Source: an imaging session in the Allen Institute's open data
# A motor cortex that was rewarded without having to learn

For half an hour, one neuron in a mouse's motor cortex controlled a water spout. The mouse won 175 of 189 trials, which looks like mastery. Yet the neuron showed no lasting rise in activity. Its signal was so noisy, and the spout so sensitive to it, that flicker alone would have won roughly six trials in ten.

That easy setting makes the session informative. It offers a look at the upper layers of motor cortex when reward is plentiful and only loosely tied to their own firing. And because the spout often moved at nearly random moments, responses to the spout can be separated from the cell that drives it. At least one cell followed the spout's steps, another treated drinking differently from dry licking, and the group's response to the start of a trial wore away. Two cells were most active together in three rare episodes of prolonged contact with the spout.

## The circuit and the task

Layer 2/3 of motor cortex combines input from sensory cortex and thalamus and passes the result to the deeper neurons that command movement. A brain–computer interface lets an experimenter decide which of its cells matters. In published work with this task, mice raised the activity of the chosen cell, called the conditioned neuron, about 2.2-fold within 40 trials, while most surrounding cells changed little (Daie and colleagues, 2026, bioRxiv preprint).

Here, 21 hand-picked cells were imaged 125 µm deep in the primary motor cortex of a four-month-old female mouse, at 19 frames per second. Nearly four minutes of rest preceded 31 minutes of task. The mouse carried the red calcium indicator jRGECO1a in a transgenic line that labels cortical pyramidal neurons. In such mice its signal falls by half in 110–180 ms (Dana and colleagues, 2018, PLoS One), whereas the published task used the slower GCaMP6s. The session's records list 920 nm laser light, far from the 1,100 nm that Dana and colleagues used in cortex, which may explain the noisy signal. The mouse was also bred to give genetic access to noradrenaline neurons, but nothing here measures them. Its previous training is unknown.

Each trial began with the spout withdrawing and a tone. Whenever the conditioned neuron's brightness exceeded a fixed threshold, the spout stepped closer, about a tenth of a second later, and faster for a brighter signal. Nine steps within ten seconds covered the required 6 mm, and the next lick released water. After two seconds for drinking, the neuron had to stay quiet for half a second before a new trial could begin.

Activity is given as ΔF/F, the percentage by which a cell is brighter than its slowly changing baseline, and changes in it are given in percentage points. An "event" is a calcium transient that stands clearly above noise, probably a short burst of spikes. The other 20 cells are called neighbours.

## Noise did much of the work

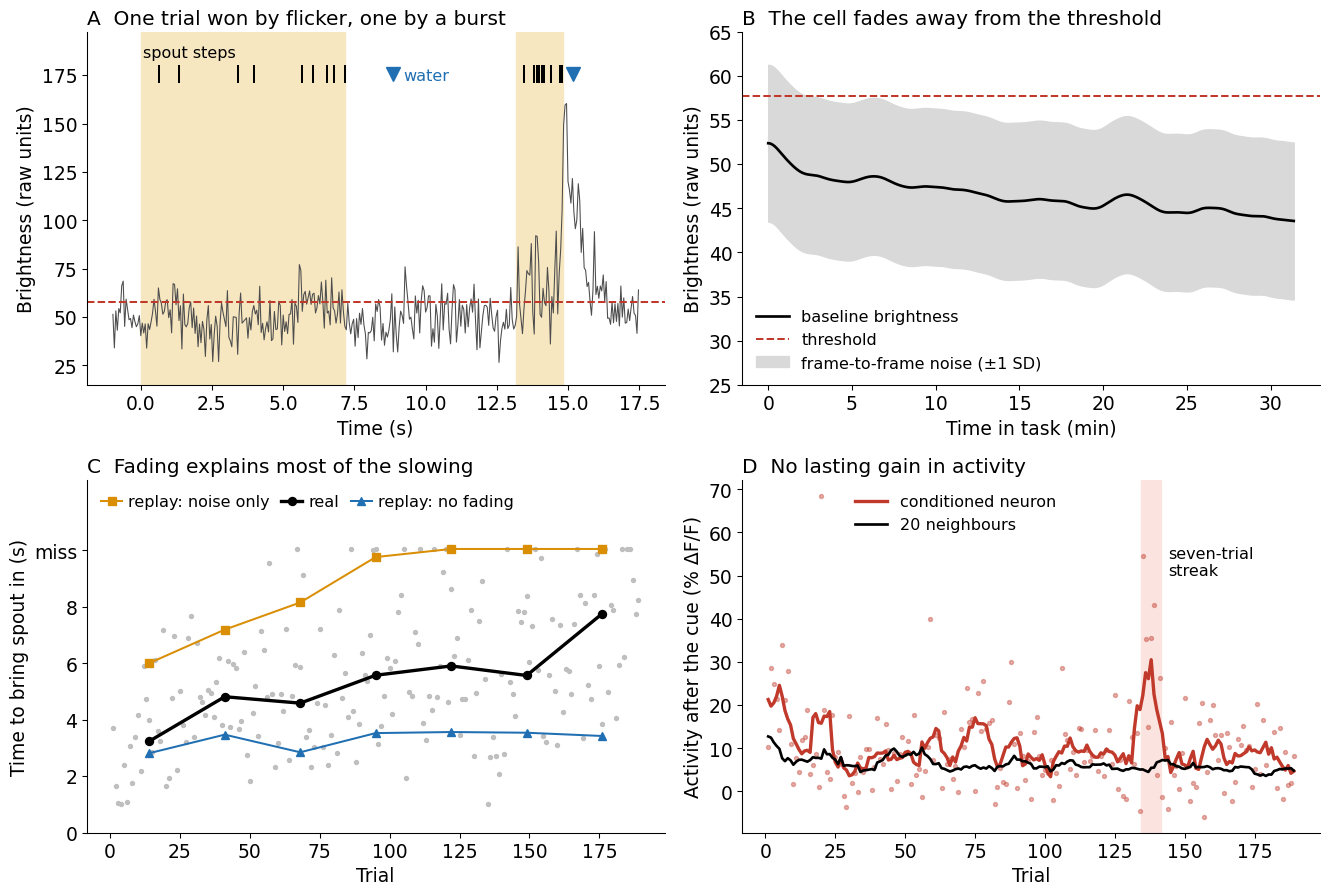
The threshold sat near the conditioned neuron's median brightness at rest, as in the published task. In the first two minutes that was only 0.8 standard deviations of frame-to-frame noise above its baseline. The signal therefore crossed it constantly (panel A; trials are shaded). Only 31% of spout steps accompanied a detectable event, and 65 of the 175 successful trials contained none, although single spikes could have gone unseen.

Replaying the recorded brightness through the spout's rule reproduces the session well, with 172 successes and trial durations that correlate with the real ones at 0.9. Replacing the neuron with its baseline plus random noise still gives about 117 successes, or roughly 80–140 if the baseline is misjudged by 2%. Noise was this effective because the spout had been made 3.3 times more sensitive than the setting saved after the rest period. At that setting, noise would have won about 9 trials and the recorded signal about 82.

In the first third of the session, noise alone would have won 94% of trials. In the last third it would have won only about three in ten, against the mouse's nine in ten, so the cell's real signal came to matter more. Clear events mainly bought speed: the spout took a median of 4.2 s to arrive on trials with an event and 7.1 s on trials without. Those without also accounted for 13 of the 14 misses.

Performance worsened as the session went on. Median travel time rose from 4.2 s in the first third to 5.9 s in the last, and all the misses came after trial 66. This resembles a tiring mouse, but dimming accounts for most of it. All 21 cells dimmed, by 11–24%, probably through bleaching. The conditioned neuron lost 14%, which doubled its distance from the threshold (panel B). With that fading undone, the replay succeeds on 188 trials and slows only from 3.2 to 3.5 s (panel C).

## The conditioned neuron had good runs but no lasting gain

The conditioned neuron did follow the trial, rising by about 5 points after the tone. This timing helped only a little. Trials replayed from random starting times succeed just as often as real ones and take 5.6 s instead of 5.0 s.

Nor did its activity grow. From 0.5 to 3 s after the tone it averaged 10.9%, 9.7% and 10.2% in successive thirds of the session (panel D). Over the first 40 trials, when the published mice improved, it fell from 19% to 7%. It was actually livelier before the task, spending 9% of the rest period above 50% ΔF/F against 1.5% of the task. Neighbours fell less, from 2% to 1%, although a cell picked for being active at rest would be expected to drop the most.

Two runs stand out. In the first seven trials the neuron averaged 21% and the spout arrived in a median of 1.6 s, but the neighbours were livelier then too. The second run came about 22 minutes in. Over seven consecutive trials, the neuron's activity after the tone averaged 31%, against 8% in the surrounding trials, and the spout arrived in 2.7 s instead of 5.9 s. So strong a run appeared in under 1% of shuffled trial orders, or 3% if runs of other lengths count. It was private to this cell: no neighbour rose by more than 3 points, and the focal plane held steady. Then it ended, although six of the seven rewards had come quickly.

The neuron could therefore fire strongly without its neighbours, though one run cannot show that the mouse was steering it. Why did it not continue? One guess is that learning needs a large difference in outcome between trials with and without the right activity. Here a burst saved a few seconds, and water usually came anyway. There is still room for a subtler effect. The conditioned neuron held its event count from the first third to the last (66 and 65) while its neighbours lost 32% of theirs. It also dimmed less than most of them, which could conceal a slow rise in background firing. But three neighbours kept up their events better still, and fading hides small events.

## One or two cells register single steps of the spout

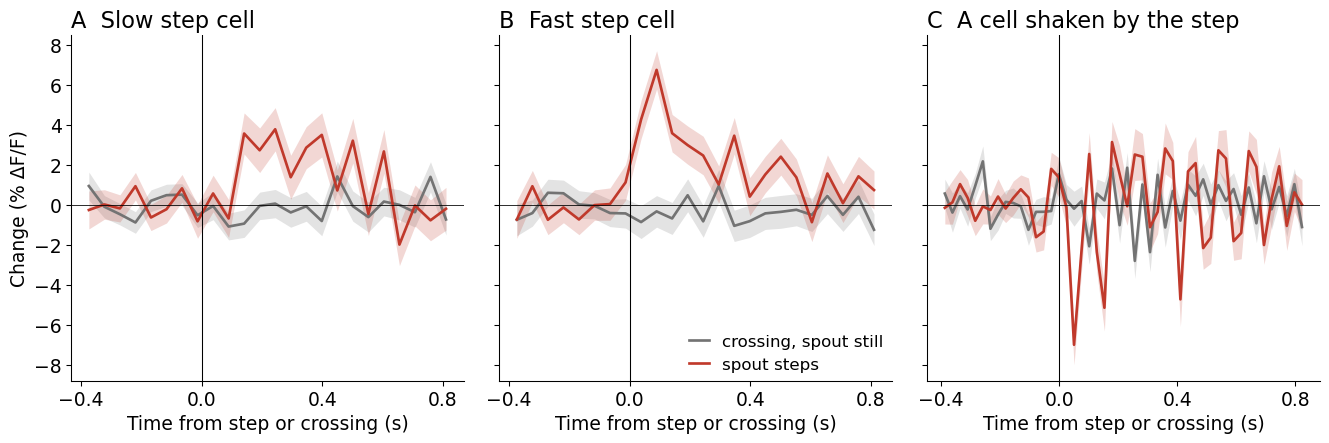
In a working interface, cause and effect are tangled, because the circuit moves the spout and the spout stimulates the circuit. The 608 mid-trial steps that fell well away from any event in the conditioned neuron help to separate the two, since noise largely set their timing.

Two neighbours brightened most clearly after these steps. A slow cell rose at about 0.15 s and stayed up until half a second (panel A), and a fast cell peaked within about 0.1 s (panel B). Their mean responses were 2.7 and 4.2 points. Both responded in both halves of the session, and also early in the approach, when the spout was still far from the tongue. Neither responded to 755 threshold crossings after rewards, when the spout stayed still (grey; bands are standard errors). The average of all neighbours did not change.

Each step also appears to have shaken the image. The brightness of seven neighbours oscillated for half a second or more, mostly at about 11 cycles per second, a ringing that suggests vibration rather than calcium (panel C). The fast cell's response began almost at once and lifted its signal evenly, with few distinct events, so it could be either firing or a mechanical effect. The slow cell shook too, but its rise included distinct calcium events, whose rate went from 10 to 18 per minute after isolated steps.

The slow cell behaved like a monitor of the moving spout. It jumped by 12 points at trial start, when the spout withdrew and the tone sounded. During trials it averaged 11% just after steps and 6% in the pauses. It shut off within half a second of water, and its event rate fell from 12 to 4 per minute. The mouse seems to have noticed the steps too: about 0.2 s after those in the last part of the approach, spout contacts rose from 0.5 to 1.2 per second, although a nearer spout is also easier to reach.

Touch is a possible route. In the published apparatus a pole on the spout reports its position to the whiskers. In whisker motor cortex, input from somatosensory cortex and thalamus reaches both pyramidal cells and the interneurons that inhibit them (Goz and Hooks, 2023, eNeuro), an arrangement that could confine excitation to a few cells. The motor's sound, its vibration or a small flinch could also drive the response.

## Water brings a brief burst, then a lull

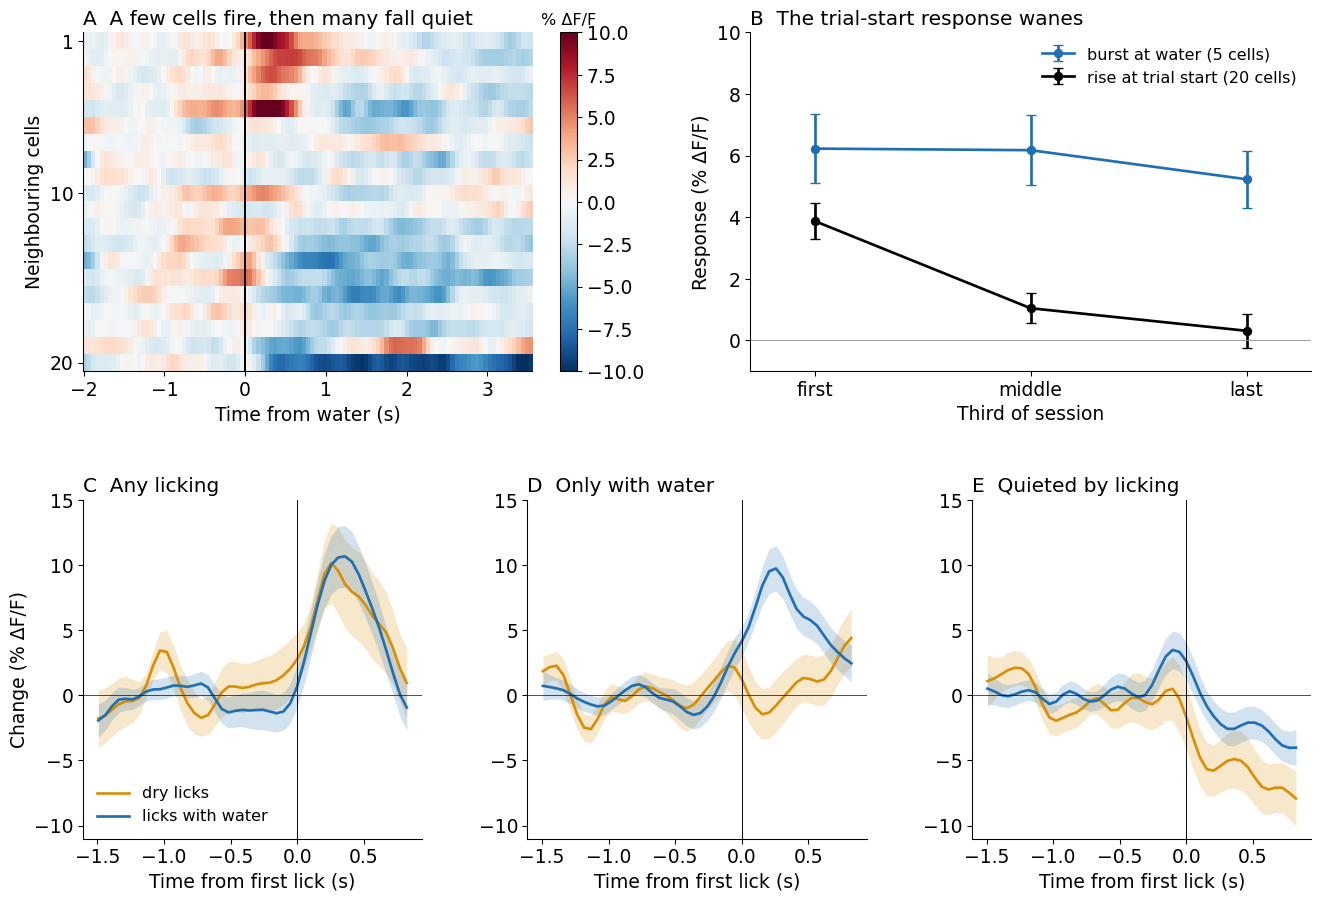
In the first 0.6 s after water, five of the 20 neighbours increased their activity, by 3–9 points. From 1 to 2.5 s, eleven were less active than during the approach and none was significantly more active (panel A; each cell counted differs from a time-shifted control at p < 0.01). The neighbours' event rate fell from 5.2 to 3.3 per cell per minute. The pattern across cells repeated on alternate trials, with correlations of 0.9 for the burst and 0.8 for the lull.

The mouse often licked before the spout had fully arrived, which allows licking to be separated from drinking. One cell rose about equally for 46 dry bouts and 107 rewarded ones, by 8 and 9 points (panel C). Another ignored dry licks and rose by 8 points for rewarded ones (panel D). Its rise began slightly before contact, so it may signal the spout's arrival or a more vigorous lick, and not the water itself.

A third cell was quieted by licking, even dry licking (panel E). It produced 3.4 events per minute while the mouse licked and 9.8 at other times, and its recovery waited for the tongue to stop. About a second after water it was back at 10% if the drink had been short, and still at zero if the drink was long. Inhibition recruited by the licking movement would explain this.

The wider lull does not seem to follow the tongue. It was just as deep when licking had already stopped. It was absent after 28 dry bouts (+0.4 points, against −2.4 after water), though these were shorter and the spout often kept stepping. It also took activity only slightly below the level between trials. The simplest reading is that reward ends the drive that sustains these cells during the approach, including the stimulation from the moving spout. Active inhibition is not required.

Some of this signal is shared across the field and could come from surrounding fibres. Six of the eleven decreases, and four of the five increases, survive removal of the shared part. Allowing for brain movement, which itself accompanies licking, leaves at least three quarters of the lull and half of the burst.

## The response to a new trial wears away

Nine neighbours became more active in the seconds after a trial began. Averaged over all 20, this rise shrank from 3.9 points in the first third of the session to 1.1 and then 0.3 (panel B above). Sixteen of the 20 cells moved in that direction, and the nine responsive ones lost about half of their response. The contrast flattened from both sides, with less activity after the tone and relatively more before it.

Fading is an unlikely explanation, because other signals survived. The burst at water was 6.2, 6.2 and 5.2 points across the thirds, and the slow step cell kept its full trial-start response. The decline also remains after allowing for the smaller number of steps late in the session. And the mouse had not stopped caring about water. It collected every available reward, on average 0.24 s after the spout's arrival early on and 0.13 s late.

One guess is that each trial initially triggered a general mobilisation, arousal or body movement, which the mouse later dropped. Brain movement after the tone, a rough sign of body movement, did shrink from about 0.4 to 0.2 µm and was larger on trials with larger responses, though it explains only part of the decline. Ordinary habituation to the tone would look similar. No pupil or direct body measurements were available to decide between these.

## Two cells share a few rare episodes

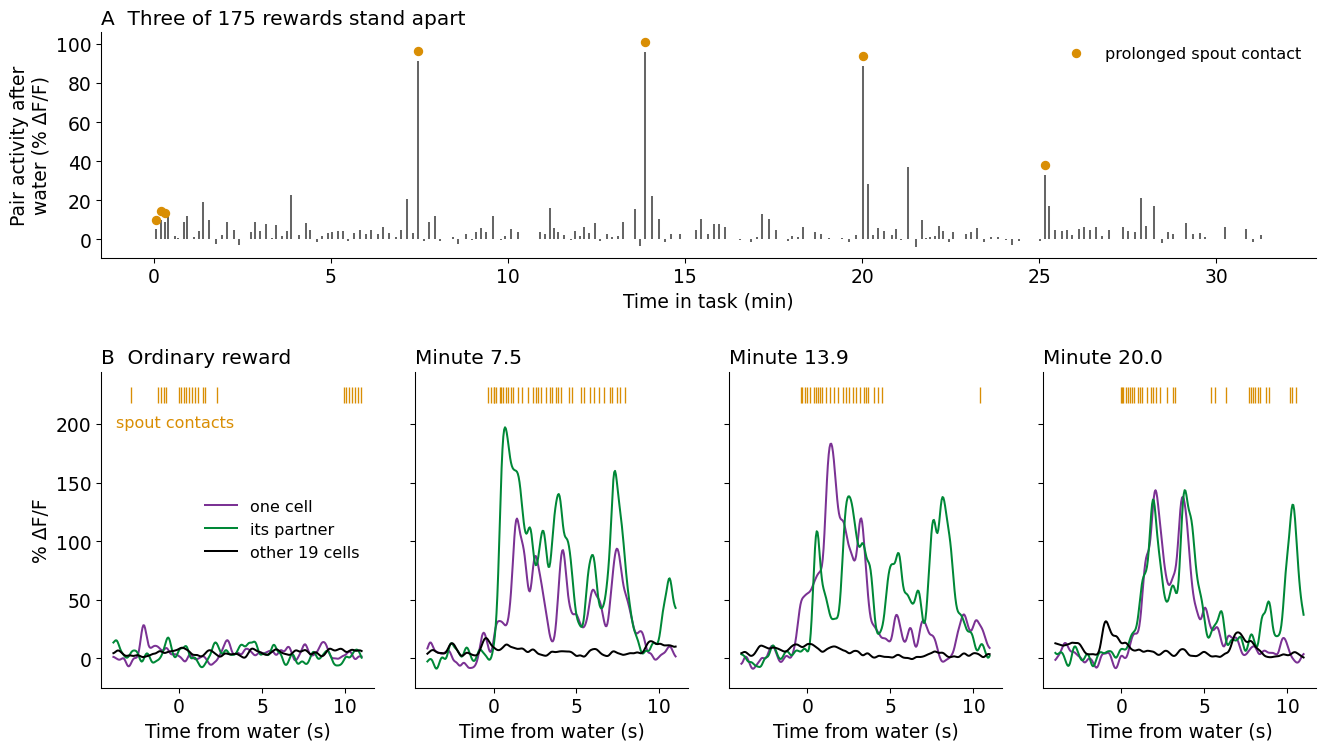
The most striking sustained activity in the field had little to do with the interface. After a typical reward, two particular neighbours averaged 4% ΔF/F. After three rewards, at 7.5, 13.9 and 20.0 minutes, they averaged 89–96% and stayed high for a total of 5–10 s each time. The other 19 cells remained near 6%.

Each episode coincided with unusually persistent contact with the spout: 8–11 contacts in a window after drinking that normally held two. A fourth, weaker episode, with the same persistent contact, followed at 25.2 minutes. Prolonged licking alone was not enough, since the first three rewards of the session drew just as many contacts and barely engaged the pair. The two cells also had shorter activations at other times, and one, at 21.3 minutes, matched the fourth episode without any prolonged contact.

They are not one neuron seen twice, because their peaks often came at different moments and they were only weakly correlated at rest (0.13). The brain shifted by about 2 µm or less during the three large episodes, too little to plausibly double their brightness.

My guess is grooming, with paws or tongue repeatedly brushing the spout. If so, these cells belong to a movement that the task never asks for, and a trial average would label them unresponsive. The four episodes came five to six minutes apart, but so few, noticed after the fact and without video, establish neither the behaviour nor a rhythm.

## Sparse events in a stable network

The cells' activity consisted largely of infrequent events. The median cell produced 4.8 per minute, with a range of 1.7 to 8.9. A typical event reached 36% ΔF/F and lasted about half a second, while the largest one in a hundred exceeded 150%. Even the five cells excited at reward produced a detectable event on only 9–21% of rewards. Their dependable averages reflect a change in the odds of firing, probably together with activity too small to resolve.

In an average second, 1.6 of the 21 cells had an event. Occasionally many fired together: six or more did so in 2.7% of seconds, against about 1% when each cell's timing was shifted by a few seconds. The brain moved twice as much as usual in those seconds, so they may mark body movements. Pairs were otherwise weakly correlated, at 0.08 on average in the task and 0.11 at rest. Which pairs went together was partly carried over from rest to task (correlation 0.51 between the two patterns), and the conditioned neuron kept similar partners (0.67). Stable shared inputs would produce this, though so would background fluorescence shared by nearby cells.

## What this session adds

In this one mouse, several ingredients of interface learning were present. At least one cell registered the spout's movement, others marked its arrival and the reward, and the conditioned neuron fired strongly without its neighbours for several trials running. No lasting gain followed, even late in the session when noise alone no longer won most trials. The suggestion, which a single session with 21 selected cells and no harder version for comparison cannot prove, is that feedback and reward are not sufficient. When noise moves the spout and water nearly always comes, the circuit may have too little to learn from.

